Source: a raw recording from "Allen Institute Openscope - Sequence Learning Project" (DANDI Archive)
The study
Head-fixed mice on a running wheel passively watch three 2 s natural movie clips (A, B, C) while two-photon microscopy images four visual cortical areas at two depths each. Random-order sessions come before and after training sessions that repeat A-B-C. The collection was made to ask whether cortical neurons come to predict a learned sequence, and whether this is common to several areas.

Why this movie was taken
It samples a training session (repeats 289-299 of 500, 29 min in; one earlier training session on record). Awake female mouse, 146 days, Cux2-CreERT2;Camk2a-tTA;Ai93; primary visual cortex, 280 µm deep. GCaMP6f in upper-layer excitatory neurons brightens when a cell fires. Left: fluorescence. Right: same field as dF/F against each pixel's median in this clip, 0% black to +95% white; flickering speckle is noise. 142 frames over 59.32 s, about 0.42 s apart, each averaging 4 raw frames, so fast events are blurred; smoothed, motion-corrected. Pixels 1.2 µm. Clip B is on at 0 s; then C at 0.8, A at 2.8, B at 4.8 s, repeating every 6 s without gaps. Recorded running: 0 cm/s until about 33 s, 1 at 33-36 s, then 5-11 to the end.

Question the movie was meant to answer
Which cells, if any, change in fluorescence, when, and does this relate to the clips, their order or running?

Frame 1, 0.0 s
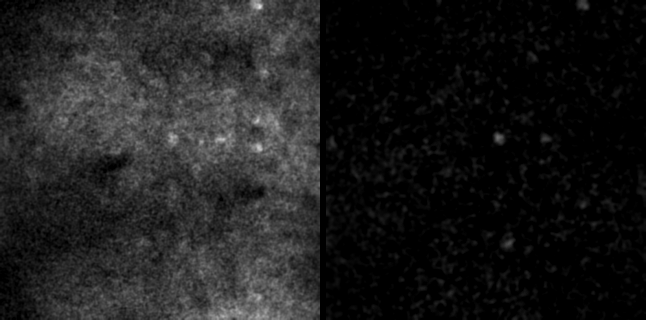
The upper-layer excitatory neurons of primary visual cortex show little activity here: in a field about 0.4 mm wide, only a handful of cells are above their usual calcium level. Two cell bodies near the middle, one at the upper edge and a fainter one below stand out in dF/F, at sizes fitting single somata. Other somata, including two about 30 µm apart, look bright in raw fluorescence but not in dF/F, so they have high resting GCaMP6f signal without extra activity now. Isolated spikes in other cells would often go unseen in a field this wide (PMC8060029). The diffuse glow between cells is mostly neuropil, the mesh of dendrites and axons, and the dark patches are probably blood vessels that carry no indicator.

At 280 µm these cells probably sit in deep layer 2/3, close to its border with layer 4 (PMC7092962). They receive visual drive from layer 4 or the thalamus, along with recurrent and feedback input, while local inhibition keeps firing sparse. Spikes open voltage-gated calcium channels, and GCaMP6f brightens as calcium binds, then dims over several hundred milliseconds, so the signal trails firing.

The mouse is stationary and clip B is ending. The active cells could be responding to B, carrying calcium over from earlier, or firing spontaneously; one frame cannot say. Recurrence every 6 s would favour clip drive, and the later running tests arousal or locomotion. Proving prediction would need comparison with random-order sessions.

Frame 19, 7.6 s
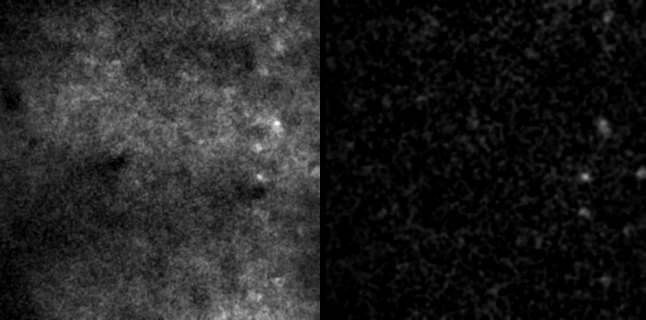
Different pyramidal cells take brief turns firing, with few detectable events between. The cells active at the end of B lose their signal by 1.3 s, which fits GCaMP6f unbinding calcium after firing stops. During C, one neuron at the side edge of the field reaches the top of the dF/F scale at 2.5 s and is back to baseline by 3.8 s, so it probably fired a short burst. Few cells respond to A or to the start of the next B. Now, 0.8 s into C, four other somata on that same side are moderately active, one of them beside the cells with high resting signal. That neighbour and an upper soma were already rising at 6.7 s, just before C, so C did not start their activity.

The first group stays quiet throughout the next B, which weakens simple clip locking for those cells. The new group was not active at 1.3 s, 0.5 s into the previous C. The mouse is still stationary, so running does not explain these events; variable visual responses or spontaneous recurrent activity could.

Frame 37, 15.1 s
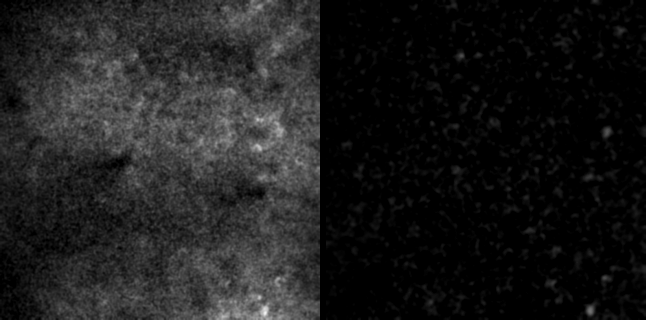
Sparse firing continues to rotate through the upper-layer population, but a few of the same cells now fire again. Clip A is mostly quiet, with one strong exception: at 10.5 s, 0.3 s before B, a neuron near the lower side edge jumps from baseline to the top of the dF/F scale, then fades through early B, so it probably fired a short burst late in A. From 12.2 to 12.6 s, late in B, several widely spaced somata brighten. At 13.9 s, 1.1 s into C, one lower neuron reaches the top of the scale, with a dark centre in raw fluorescence that fits indicator excluded from its nucleus. By 15.1 s it is near baseline, consistent with calcium clearance and GCaMP6f unbinding.

One cell active at 7.6 s, 0.8 s into C, is active again at 13.5-13.9 s, but it had already flashed at 12.6 s, 0.2 s before C began. That could be a late-B response, anticipation or spontaneous firing. Another, near the cells with high resting signal, is moderately active around both C-to-A transitions (8.8 and 15.1 s). Two matches suggest clip-related drive without establishing it. Running is still zero.

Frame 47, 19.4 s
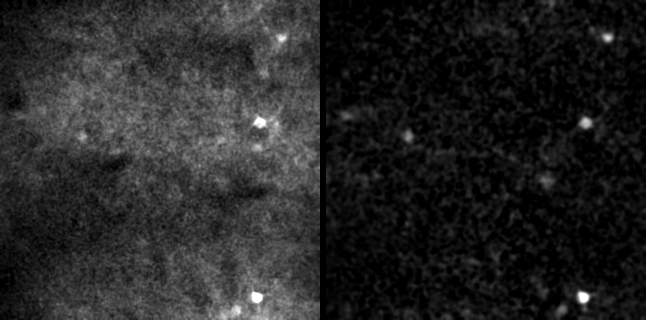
A small, scattered set of upper-layer neurons becomes active from late B into C, after near silence during A (16.0 s) and early B (17.2 s). One neuron near the lower edge goes from little signal at 18.1 s to the top of the dF/F scale at 18.5 s, 0.3 s before C starts, and stays there at 19.4 s. It probably fired a strong burst during B, with further spikes or slow calcium clearance sustaining the signal. By 19.4 s, 0.6 s into C, three other somata are clearly active, one of them the upper of the two high-resting cells, while a weak late-B response elsewhere has faded.

This resembles the previous cycle's quiet mid-A and busier late B and C, so clip content may be recruiting this population more strongly then. Anticipation of C cannot be separated from a response to B, and a spontaneous burst remains possible. The weaker background at 16.0 s could mean less neuropil activity or slight axial brain movement. The mouse is still stationary, so running did not trigger these responses.

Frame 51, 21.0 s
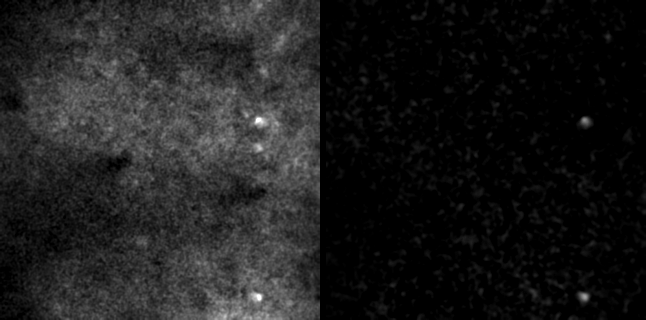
The upper-layer response peaks in mid-C and then dies away before A begins. At 19.8 s, 1.0 s into C, the upper high-resting cell reaches the top of the dF/F scale, as does one near the upper side edge. Several weaker somata across the field join them, mostly fading within about 0.8 s, which suggests only a few spikes each. The two strongest neurons, including the one at the lower edge, decay more slowly and are only dim at 21.0 s, 0.2 s into A, so their signal there is probably leftover calcium rather than a response to A.

The diffuse dF/F signal also falls by 20.6 s, still within C. Shared input to the neuropil may be waning, though slight axial motion could contribute. The high-resting cell is not the nearby soma that was active around the two earlier C-to-A transitions, so it adds no support for drive at that boundary. The mouse is still stationary.

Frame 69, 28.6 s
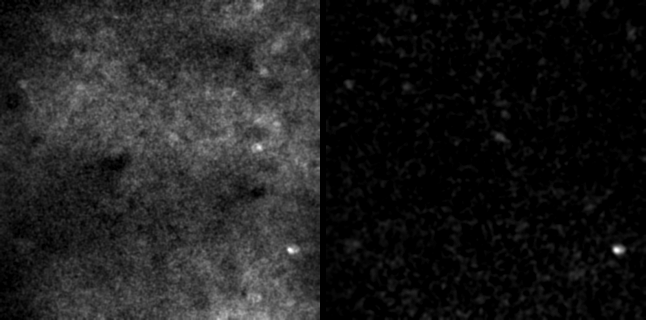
The upper-layer population again has a quiet early A and a busier B and C, but individual neurons shift their timing. The field is near baseline at 22.3 s in A. By 23.6 s, 0.8 s into B, the upper high-resting cell reaches the top of the dF/F scale, and a second soma is moderately active. The first is still bright at 24.8 s, as C begins. That outlasts expected GCaMP6f decay after a single short burst, so it probably kept firing. A close neighbour rises as it fades, and by 26.1 s a lower cell and a few weak ones join; all are near baseline at 27.3 s, in A.

The high-resting cell fired from early C in the last cycle and from early B in this one, so it follows neither phase strictly. At 28.6 s, 0.2 s before B, the neuron near the lower side edge that fired late in A at 10.5 s is strongly active again, at nearly the same clip phase. It was silent late in A at 16.4 and 22.3-22.7 s. A variable late-A response, anticipation of B or chance recurrence of spontaneous firing are all possible. Running is still zero.

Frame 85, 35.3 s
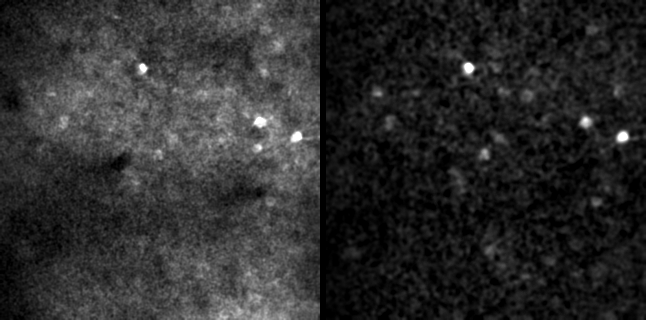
Upper-layer neurons become more active as the mouse begins to move, and this time the rise starts in A. The neuron active at 28.6 s is near baseline by 29.9 s, and only a few cells respond moderately through B. In C one upper neuron is moderate to strong (31.1-32.4 s) and little else responds. The lower high-resting cell brightens from 32.4 s, late in C and before movement is recorded, saturates at 33.7 s in A and is near its usual level by 35.3 s. At 34.1 s, 1.3 s into A, several scattered somata brighten and an upper neuron begins to climb. The other high-resting cell is strong by 34.9 s, too soon after B began for a B response. By 35.3 s, 0.5 s into B, the upper neuron and one at the side edge reach the top of the dF/F scale; a thin process joining the latter is probably its calcium-filled dendrite.

The diffuse dF/F signal also jumps above any earlier level, suggesting more neuropil input, although movement could shift the focal plane. In other work locomotion raises excitatory responses to visual stimuli in layers 2/3 and 4 of V1 (PMC5030095). That fits the 1 cm/s running, but the speed is a 3 s average, so its onset cannot be ordered against the cells, and clip drive or spontaneous firing remain possible.

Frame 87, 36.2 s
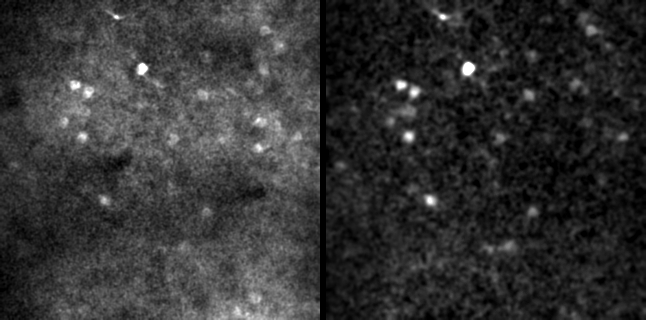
Activity across the upper-layer population surges late in B, 1.4 s into the clip, as the mouse moves from barely walking to running. About sixteen sites are above roughly 37% dF/F, against six at most while it was stationary, and dF/F averaged over the field reaches about 11%, against 5% at most before. Within the surge the active set changes. The cell at the side edge fades over 0.9 s and the upper high-resting cell has mostly faded by 35.8 s, both fitting calcium clearance. The upper neuron stays at the top of the dF/F scale, so it probably keeps firing. On the opposite side, two adjacent somata go from moderate to strong within 0.4 s, and two others rise from weak signal. A bright spot with thin processes at the upper edge is probably an active dendrite or the edge of a cell body.

The surge fits locomotion-related gain acting on a B response. Speed is known only as 3 s averages, so B content and running onset remain entangled. The diffuse rise suggests broad neuropil input. Axial motion could contribute, although the vessels keep their place.

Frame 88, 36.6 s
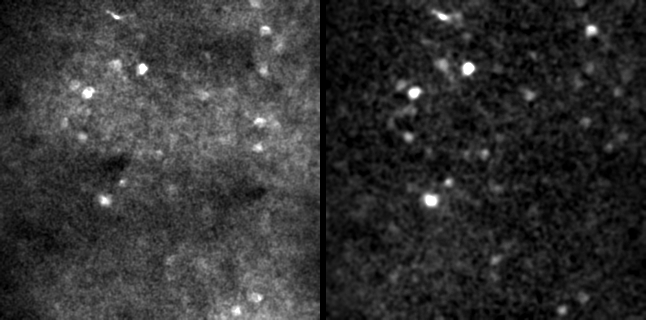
The upper-layer neurons recruited during B now diverge, 0.2 s before C begins and with the mouse running, while the diffuse signal stays at its peak. Of the two adjacent somata, one climbs to the top of the dF/F scale while its neighbour drops from strong to moderate in 0.4 s, so the pair is not simply following shared local input. A lower neuron also reaches the top, and one near the upper opposite edge goes from moderate to strong, while another soma on the pair's side dims. The upper neuron remains at the ceiling, consistent with continued firing. The process at the upper edge also stays bright.

The rises probably reflect new spikes late in B, and the falls calcium clearance after short bursts. Locomotion-related gain could help, but anticipation of C cannot be separated from it. Several weaker somata vanish as others appear, and the fine tissue texture has matched its stationary pattern slightly less well since 35.8 s. Either a small focal shift during running or the raised neuropil signal could cause that.

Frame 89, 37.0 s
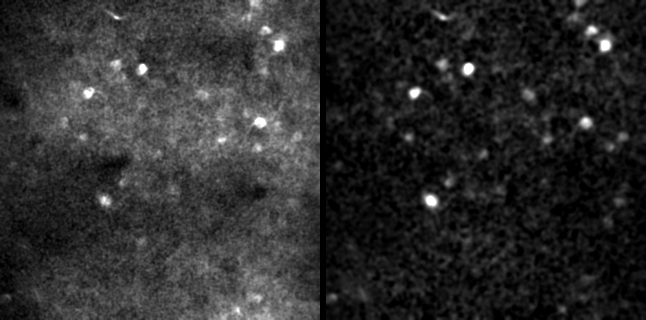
The upper-layer population brings in new neurons as clip B gives way to C, about 0.2 s into C, with the mouse running. Beside the upper-edge cell that had just become strongly active, a neighbour jumps from near baseline to the top of the dF/F scale in one step, while the first cell stays strong. Both somata are visible and distinct, so these are two active cells, not one displaced by movement. One of the high-resting cells also rises from weak to strong, with a faint process leaving it that is probably a dendrite.

A response to C is possible, but visual latency, indicator rise time and frame averaging leave little room for it, so firing may have begun late in B. Running gain or spontaneous bursts remain alternatives. The upper and lower neurons hold at the ceiling through the transition, from continued spiking or slow calcium clearance, while the upper-edge process, the diffuse signal and several weaker somata dim.

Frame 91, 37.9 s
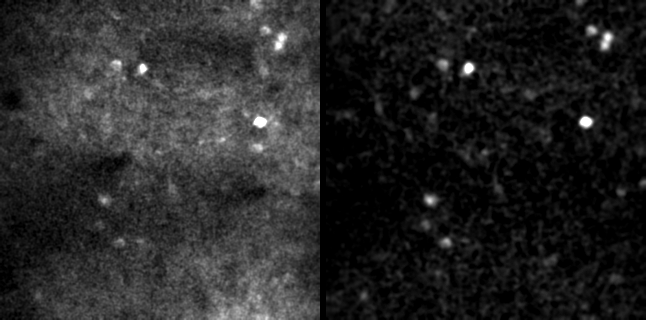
Upper-layer activity narrows to a few strongly firing neurons by mid-C (1.1 s in) while the mouse runs. Below the upper-edge pair, the high-resting cell already strong at 37.0 s climbs to the top of the dF/F scale by 37.4 s with fine processes leaving it, probably calcium-filled dendrites. It is still there at 37.9 s, as is the upper neuron, so both probably kept spiking. Beside the pair, a third soma goes from moderate at 37.0 s to the ceiling 0.6 s into C; most of that climb could be a C response, although it started near the boundary. Other cells decay: one falls from the ceiling to weak within 0.9 s and the lower neuron dims, consistent with calcium clearance after bursts.

In the last 0.4 s, the diffuse signal drops, several weak somata vanish, and two lower somata and a faint cell with a thin process appear. So many small changes at once could include axial motion during running, but the fine tissue texture does not shift abruptly then, so some probably reflect firing.

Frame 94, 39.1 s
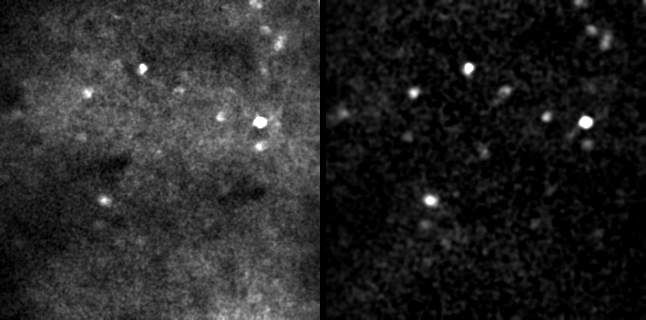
Upper-layer neurons keep firing as clip C ends and A begins, some newly and some again, whereas in most stationary cycles activity was fading at this transition. Two scattered somata brighten by 38.7 s, just before A starts, and are brighter still at 39.1 s, 0.3 s into A. One of them is the member of the adjacent pair that reached the ceiling late in B and had dimmed by 37.9 s, so it fires a second time within one cycle. Their climb at fixed positions fits accumulating spikes better than axial motion, and its onset points to late C, anticipation or spontaneous firing rather than a response to A. The lower neuron, moderate after its earlier burst, jumps back to the top of the dF/F scale between 38.7 and 39.1 s, so it fired again; a quick A response is possible there. A soma with a dim centre, fitting nuclear exclusion, appears too.

One upper-edge cell rebounds to near the ceiling at 38.3 s before the group decays, consistent with calcium clearance. The upper neuron dips slightly at 38.3 s and recovers, so it is probably still spiking. Its high signal across B, C and early A argues against drive by one clip and fits running-related excitability, though one bout cannot prove it.

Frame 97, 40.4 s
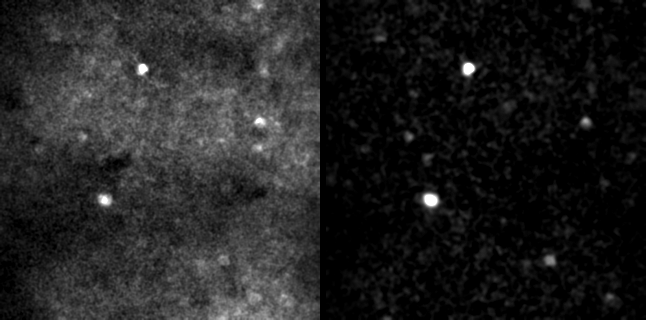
The upper-layer population falls back to sparse firing during clip A although the mouse keeps running, so locomotion alone does not hold it active. The scattered somata that brightened around the C-to-A transition are weak or gone by 39.5 s, and the upper-edge cells fade with them. This resembles the quiet A of most stationary cycles, which suggests that A drives few of these cells. Calcium clearance can explain much of the loss. So many cells dimming within 0.4 s leaves axial motion possible, although the vessels and tissue texture do not change noticeably at that step.

The upper neuron stays at the ceiling and the lower one brightens further in raw fluorescence, so both probably kept spiking well into A. For the lower neuron, this fits an A response or running-related excitability. The high-resting cell instead declines to moderate over 1.3 s, as expected when firing wanes. One soma on the opposite side is briefly moderate at 40.0 s. A moderate and a weak soma toward the lower side edge are active at 40.4 s, 0.4 s before B, too isolated to call anticipation.

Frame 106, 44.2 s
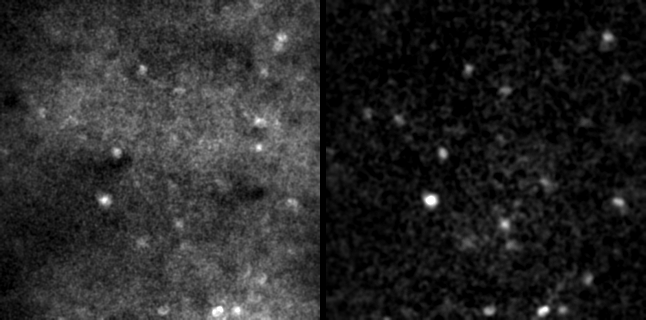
Upper-layer neurons give a moderate B response and a brief lull as C begins, then a scattered new group is recruited in mid-C. Two somata toward one side edge are moderate to strong from 41.2 to 42.1 s; one was already moderate at 40.8 s as B began, so B cannot have started it. Late in B (42.1-42.5 s) three lower somata join, one close to the ceiling, and nearly all are dim by 42.9 s, 0.1 s into C. Some of this loss could be axial motion, because many cells dim together.

At 44.2 s, 1.4 s into C, several somata along the lower edge light up, one close to the ceiling, with others beside the upper edge, a vessel and the side edge. Most were weak or silent at 43.8 s. A late C response fits best, as activity also rose in some stationary C clips, but anticipation of A or a spontaneous burst remains possible.

The upper neuron falls from the ceiling to weak between 42.1 and 43.3 s, then rebounds to about 80% of the scale at 43.8 s, 1.0 s into C, although running continues. Locomotion alone therefore does not sustain it, and both B and C may drive it. The lower neuron stays at the ceiling throughout B and C, probably still spiking.

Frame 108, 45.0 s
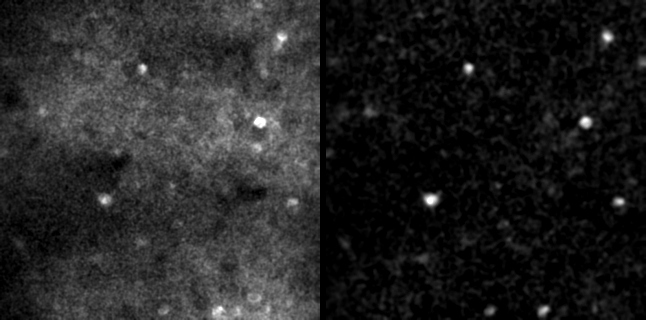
One active set replaces another in the upper layers as clip C gives way to A, with the mouse still running. The scattered mid-C group does not last: the soma beside the vessel and several central cells fade by 44.6 s and are almost gone at 45.0 s, as expected after short bursts, although so many dimming together could include axial motion. One lower-edge neuron peaks at 44.6 s, late in C, then falls to moderate.

The upper high-resting cell stays near its usual level until 44.6 s, then jumps close to the ceiling by 45.0 s, 0.2 s into A. Two upper somata strengthen in the same step. These rises against a dimming field point to new spikes. Late C, a very fast A response or anticipation of A could each explain the timing. The same cell has already burst in early B, in C and around the start of B, so one rise here does not tie it to the C-to-A boundary. The lower neuron remains at the ceiling, so its firing probably spans this boundary too.

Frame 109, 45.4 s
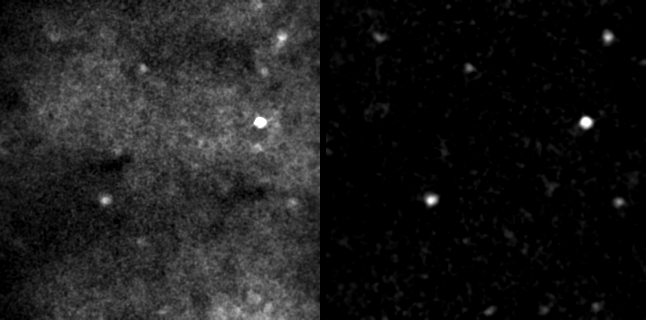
The upper-layer population returns to sparse firing 0.6 s into A while the mouse runs, but one high-resting neuron fires harder. The upper high-resting cell climbs from near the ceiling into saturation and also brightens slightly in raw fluorescence as almost everything around it dims, so it probably added spikes during A. An A response is now plausible for this later rise, although its onset near the clip boundary still allows late-C drive, anticipation or spontaneous bursting.

The two upper somata that strengthened at 45.0 s are already dimmer, the upper neuron most clearly, so their bursts were probably brief rather than a sustained A response. The cell near the side edge fades to moderate and the main lower-edge neuron to weak. Calcium clearance fits. The diffuse signal falls at the same time, as in earlier A clips, which suggests that shared neuropil input has dropped; vessels and tissue texture show no clear jump, so a focal shift is possible but not needed. The lower neuron stays strong but looks slightly weaker, perhaps as its long firing eases. Quiet A thus recurs during running, with a few exceptions.

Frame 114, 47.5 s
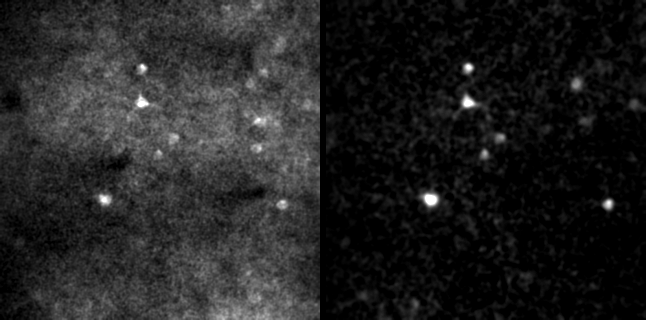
The upper-layer population stays sparse through the rest of A, then recruits a new group early in B while the mouse runs. The saturated high-resting neuron holds until 45.9 s and declines smoothly to near its usual level by 47.5 s, as expected when calcium clears after a strong burst.

The upper neuron and a triangular pyramidal soma below it, faint at 47.1 s, 0.3 s into B, both come close to the ceiling by 47.5 s. Fine processes at the triangular cell's corners are probably calcium-filled dendrites. Two central somata and a cell near the side edge also brighten; the latter sits beside the cell that faded in A. An upper soma toward that side, active through the previous B and quiet in the A between, is active again. Visual drive by B fits this timing best, helped perhaps by running. The rising diffuse signal suggests more neuropil input, although axial motion could contribute.

The lower neuron dims, then rebounds by 46.7 s, just before B, and saturates in B. Its easing was therefore only a pause, and the early rebound could reflect late A, anticipation or spontaneous firing.

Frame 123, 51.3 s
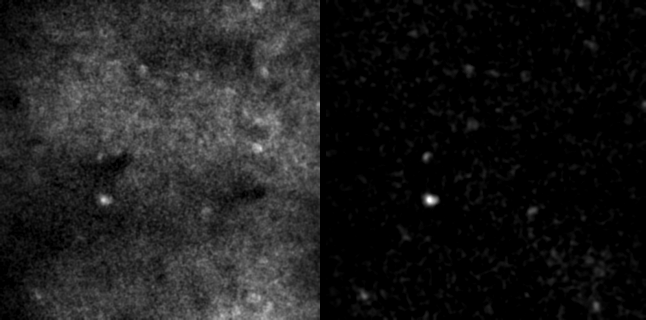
Upper-layer neurons give a short B response and then fall nearly silent through C into early A, although the mouse keeps running. By 48.0 s, 1.2 s into B, the upper neuron, one central soma and a side-edge cell strengthen, the upper soma that repeats in B stays active, and the triangular cell drops from the ceiling to weak within 0.4 s. Fast calcium clearance could allow that, but a focal shift may contribute. At 48.8 s, as C starts, almost all but the upper and lower neurons are near baseline.

At 50.1 s, 1.3 s into C, the group seen at that phase last cycle does not return, which weakens my late-C-response reading. Only isolated cells brighten, one at the side edge at 50.5 s and one beside a vessel at 50.9 s, as A begins.

The upper neuron dims in early C, then rebounds to nearly 90% of the scale at 50.1 s before becoming weak by 50.9 s. Last cycle it also rebounded strongly in mid-C, so B and C may both drive it, although it was active in A too at running onset. The lower neuron dims only slightly and stays strong into A, so it probably still fires across clips.

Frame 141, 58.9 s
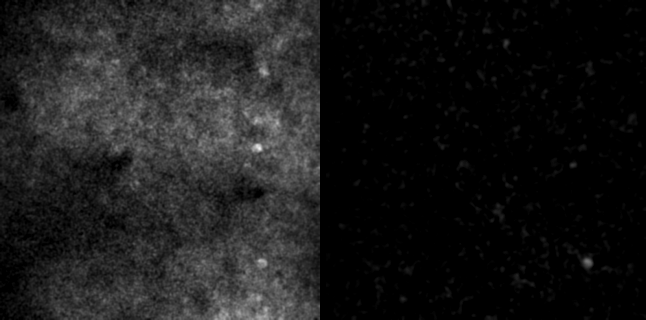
Upper-layer neurons make one more scattered B response and then fall almost silent while the mouse keeps running, so locomotion does not sustain firing. The lower high-resting neuron saturates at 52.2 s, 1.4 s into A, and stays moderate into B. It is the cell that burst in A at 33.7 s, not the one active at 45 s. Two strong bursts in A hint at A drive, but most A clips left it quiet.

At 53.9 s about ten somata are active across the field, a side-edge cell close to the ceiling, and the diffuse signal rises, consistent with visual drive recruiting both cells and neuropil. The upper soma active in the previous B clips joins again. Most fade by 55.1 s, as C begins, when one upper soma is bright; late C brings one strong side cell. At 56.8 s, on the C-to-A boundary, a central neuron goes from baseline to the ceiling and fades by 57.6 s. A soma beside the vessel flickers from B into A.

The lower neuron dims from about 51 s, holds near 40% of the scale through B and is at baseline by 56.4 s, so its firing across clips was a long episode that ended during continued running. At 58.9 s, 0.1 s into B, one moderate soma remains, too early for a clear B response. Across the clip, B recruits cells repeatedly but variably; prediction remains unproven.

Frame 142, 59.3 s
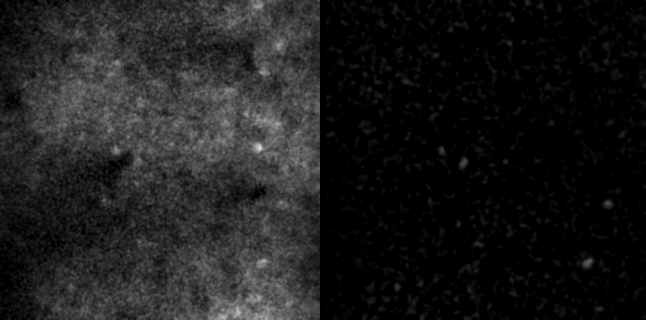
The upper-layer population is still sparse 0.5 s into B, with at most the start of a weak response as the movie ends and the mouse runs. Two neighbouring somata near the middle of the field, close to a vessel, and one near the side edge rise slightly above baseline. Their timing suits early visual drive from B, since earlier running cycles near this phase also showed cells brightening. These rises are small, however, and could be noise or a slight focal shift.

The soma toward the lower side edge keeps a moderate to weak signal. It was already raised 0.1 s into B, so its firing probably began before B could drive it; leftover calcium or a few further spikes could sustain it now. The lower high-resting neuron remains bright in raw fluorescence without a dF/F rise, so it shows no new burst. Whether this B recruits as many cells as earlier ones cannot be judged from this point.

